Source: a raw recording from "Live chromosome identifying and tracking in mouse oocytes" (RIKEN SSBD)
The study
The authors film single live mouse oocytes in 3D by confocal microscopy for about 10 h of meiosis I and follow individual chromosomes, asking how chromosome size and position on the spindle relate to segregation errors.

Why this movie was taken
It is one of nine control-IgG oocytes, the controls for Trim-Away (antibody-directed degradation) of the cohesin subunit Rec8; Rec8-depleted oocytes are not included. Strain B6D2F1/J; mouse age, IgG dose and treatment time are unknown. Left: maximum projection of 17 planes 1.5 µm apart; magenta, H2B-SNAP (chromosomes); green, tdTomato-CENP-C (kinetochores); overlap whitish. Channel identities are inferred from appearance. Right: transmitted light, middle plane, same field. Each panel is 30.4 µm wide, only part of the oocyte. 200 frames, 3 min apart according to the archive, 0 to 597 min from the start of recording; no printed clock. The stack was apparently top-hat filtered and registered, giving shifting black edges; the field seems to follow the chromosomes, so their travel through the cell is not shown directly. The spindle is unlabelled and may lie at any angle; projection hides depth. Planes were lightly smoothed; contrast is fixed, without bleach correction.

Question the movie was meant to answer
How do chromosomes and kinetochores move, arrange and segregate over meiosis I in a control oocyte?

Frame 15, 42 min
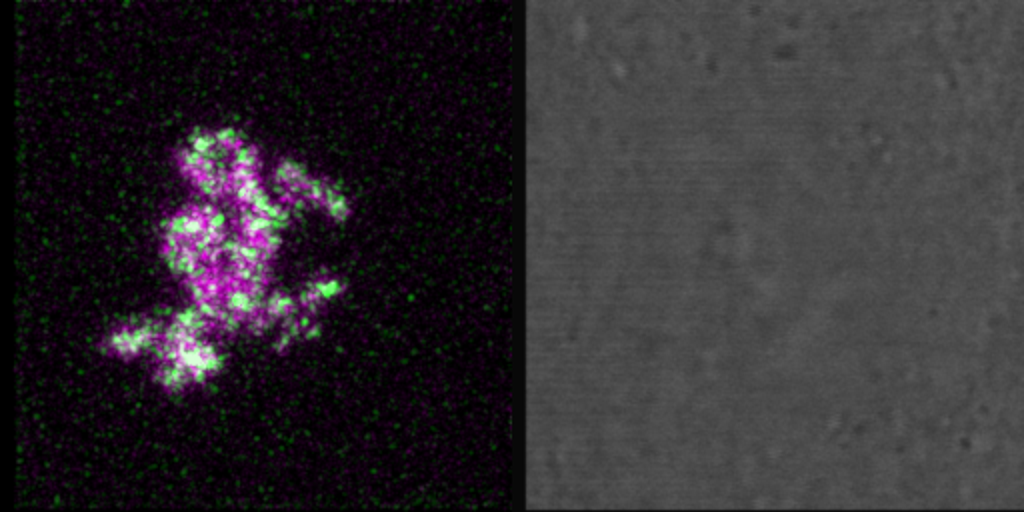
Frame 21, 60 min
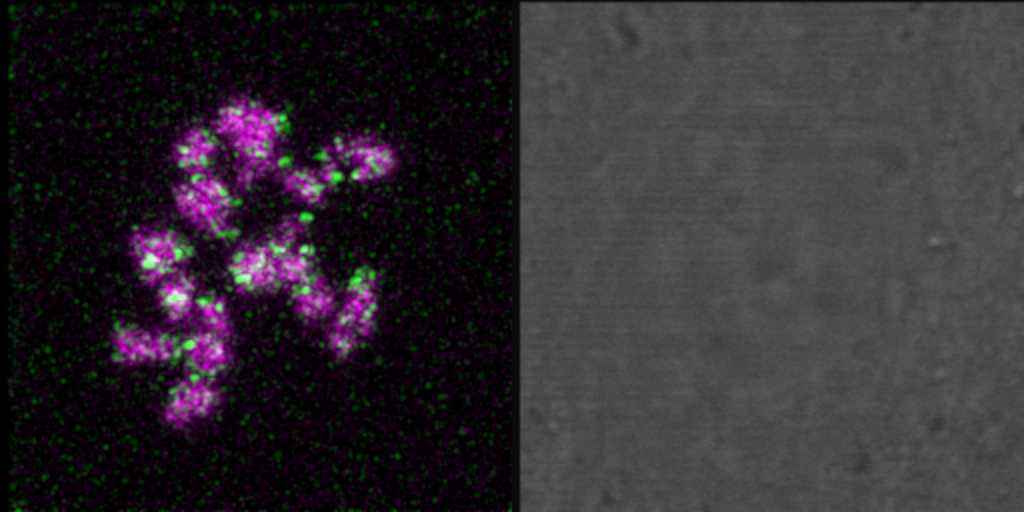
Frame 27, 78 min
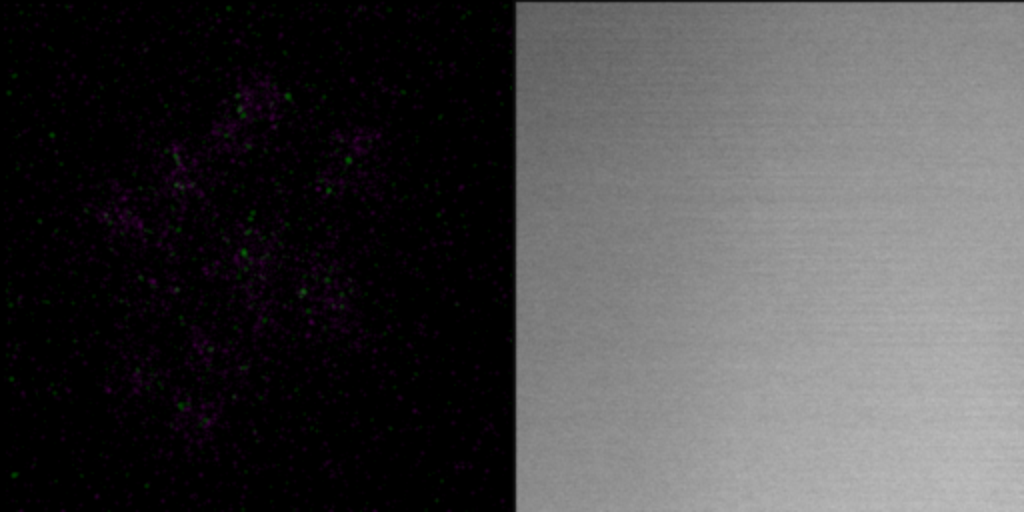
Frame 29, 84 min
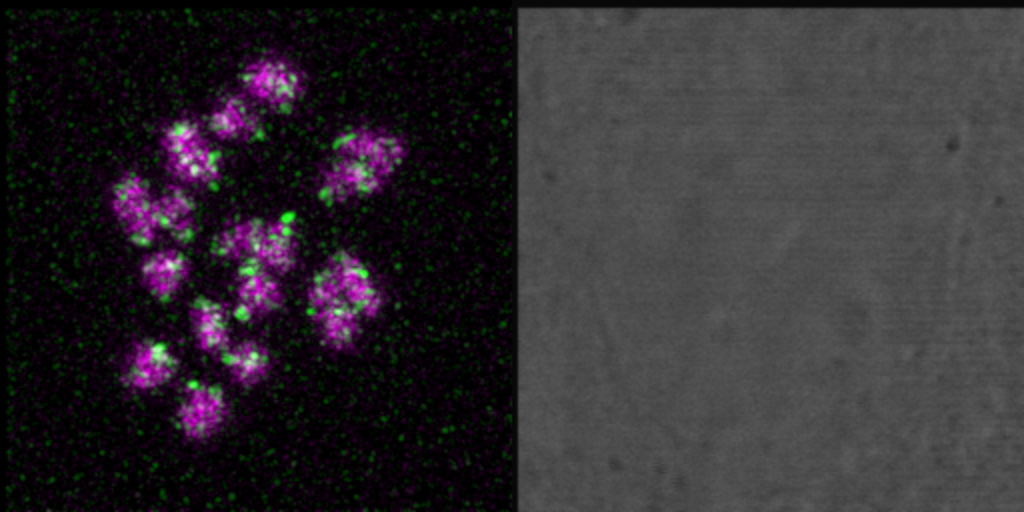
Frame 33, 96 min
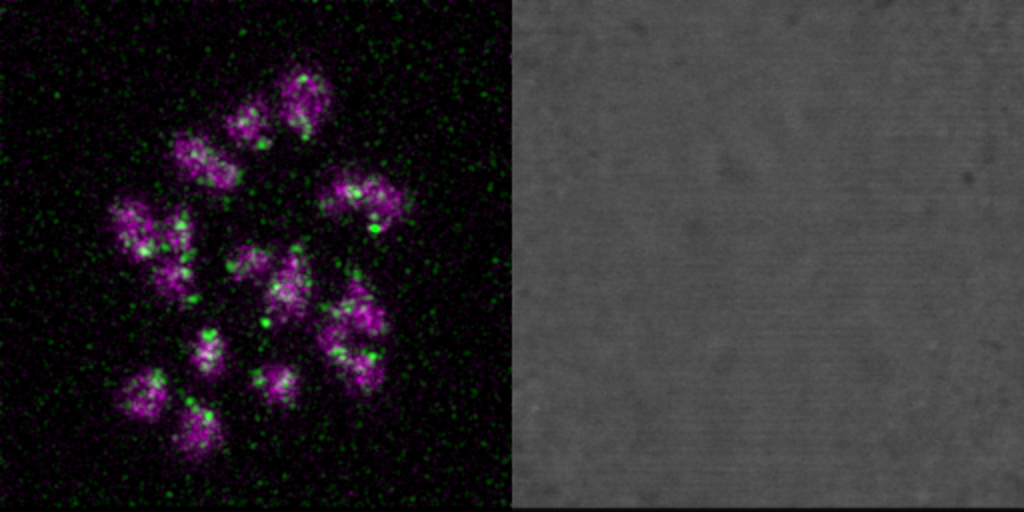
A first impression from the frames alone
CENP-C coats chromosome arms for a limited time at M-phase entry, then thins back to terminal foci. Seen: CENP-C sits in a few foci at 30 min, covers nearly all chromatin as dense speckle by 42 min, and is mostly terminal again by about 117 to 120 min while H2B stays strong. Established: CENP-C is mainly a centromere protein, and a free nuclear pool was present before breakdown without coating the chromatin. Inference: M-phase kinase activity briefly opens non-centromeric binding, and the arms later lose it to centromeres or to the cytoplasm. Reporter excess is the main competing explanation. My notes say three other controls behave alike, so it is not peculiar to this oocyte.

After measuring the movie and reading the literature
Kinetochore reporter briefly coats whole chromosomes after envelope breakdown
In four of four control mouse oocytes, a fluorescent version of the centromere protein CENP-C spread over whole chromosomes within about 12-18 minutes of nuclear breakdown and then mostly left the arms over the next hour or two; whether the natural protein does this is untested.

What cannot be tested here comes first: whether endogenous CENP-C behaves this way, whether reporter dose sets the effect, and whether a kinase causes it.

What is seen is clear. Before envelope breakdown the CENP-C reporter forms a few clustered spots with faint nuclear haze. The haze then vanishes, and in that frame chromatin between the spots is at its darkest. Within 3-6 min signal appears along the chromatin, and by 42 min it covers nearly all of it. Mean green on chromatin rises 5.6-fold from 30 to 42 min, H2B 1.6-fold. Arm signal then halves in 33 min. At 120 min about a third of the peak remains, so the first reader's end point is slightly early.

The sequence occurs in 4 of 4 control oocytes: haze lost, chromatin minimum, coat 12-18 min later, arm half-decay 33-57 min. Two oocytes, other3 and other4, keep a second shoulder before decay, so the time course is not identical.

The data have been projected and top-hat filtered, which could hide diffuse arm signal before breakdown and exaggerate the rise. It does not readily make the whole event. Summed green on chromatin rises 2.0- to 3.3-fold above its pre-breakdown value in three movies and about 3.1-fold in other4, while H2B rises at most 1.31-fold; overlap in a maximum projection cannot increase a sum. Overlaying three copies of later frames does not reach the peak in any movie, though only narrowly in other3. Bleaching fails too: the sum falls 39-70% in the first 90 min and only 3-14% in a later 90 min.

The order is informative. Overflow of abundant nuclear protein should be greatest while the nucleus is closed; here the coat forms after the haze disperses. Some change in chromatin or CENP-C at M-phase entry is therefore inferred. CDK1 phosphorylation aids CENP-A binding by CENP-C in chicken cells, which suits later restriction better than initial spread. CENP-C also contacts the H2A-H2B acidic patch, so weak arm binding is plausible.

The main doubt is the reporter. It presumably adds to endogenous protein, and peak size varies about 1.8-fold between oocytes. Staining endogenous CENP-C 10-20 min after breakdown, with a dose series, would decide.

An apparent second coat at anaphase was dropped, because chromosome crowding can produce it.

The record does not mention arm signal, and the source paper could not be reached. The nearest paper opened, PMC13679647, uses a similar reporter in mouse oocytes and describes kinetochore localization in the passages read. The timed coat is what remains unreported in that limited search: mainly a caution for this reporter in early prometaphase, with a modest chance of new biology.

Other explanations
1. Pure reporter excess or generally sticky early chromatin, with endogenous CENP-C absent from arms. For: an exogenous reporter, a visible free pool, peak size varying between oocytes. Against as a full account: no coat when the nucleus held the free pool; coat only afterwards, then loss. Not excluded; about 0.25.
2. Projection, top-hat filtering or condensation. Filtering hides diffuse arm signal before breakdown and probably exaggerates the rise. Condensation is real in these frames: low-percentile H2B rises 1.7-2.1-fold, but the same green measure rises 8- to 23-fold. Overlap in a maximum projection can raise arm values but cannot raise summed signal. Three overlaid copies of later frames give 21, 11, 18.5 and 14 against peaks of 47, 43, 21 and 27; the margin is slim in other3. Contributor likely; about 0.08 as the whole cause.
3. Bleaching: contributes perhaps 3-14% per 90 min; about 0.02 as the whole fall.
4. A thin perichromosomal layer instead of chromatin binding: edge profiles show no rim enrichment, but projection cannot exclude it. About 0.05.

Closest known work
PMC13679647 (passages opened), the nearest: mNeonGreen-CENP-C from injected mRNA in mouse oocytes, imaged from prometaphase I, reported at kinetochores. Same cell and kind of reporter; no arm coat in the passages read, figures not seen. Left as new: the timed coat after breakdown and its decay.
PMC8942963 (passages opened): FRAP in chicken cells; CENP-C is mobile in interphase, less mobile in mitosis, and CDK1 phosphorylation aids CENP-A binding. Concerns centromeres, not arms or oocytes.
PMC10721191 (passages opened): in Drosophila oocytes excess CID (CENP-A) spreads on chromatin and recruits CENP-C. CENP-C off centromeres, but driven by ectopic CID and not described as a transient at breakdown.
PMC5472775 (passages opened): CENP-C contacts the H2A-H2B acidic patch of nucleosomes; makes weak general binding plausible, shows no such timing.
PMC4236741 and PMC4794243 (abstracts only): CENP-A misplacement, with ectopic CENP-C in the former.
PMC7868151 (opened) and PMC12618256 (opened, no match): not informative.

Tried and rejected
A second coat at anaphase/telophase I looked likely, since mean CENP-C in the mask rises again in all four movies. A packing control (overlaid metaphase frames, spots rescaled) reaches the late arm values at about two copies in three movies and between three and four in other4. Crowding is sufficient, so no second coat is claimed.
Steady spot contrast was first used as the argument against bleaching; it is weak because coat speckle contaminates it, and was replaced by early versus late loss of summed signal.
A surface layer was sought and not seen. Bleed-through, saturation and gain changes were rejected.

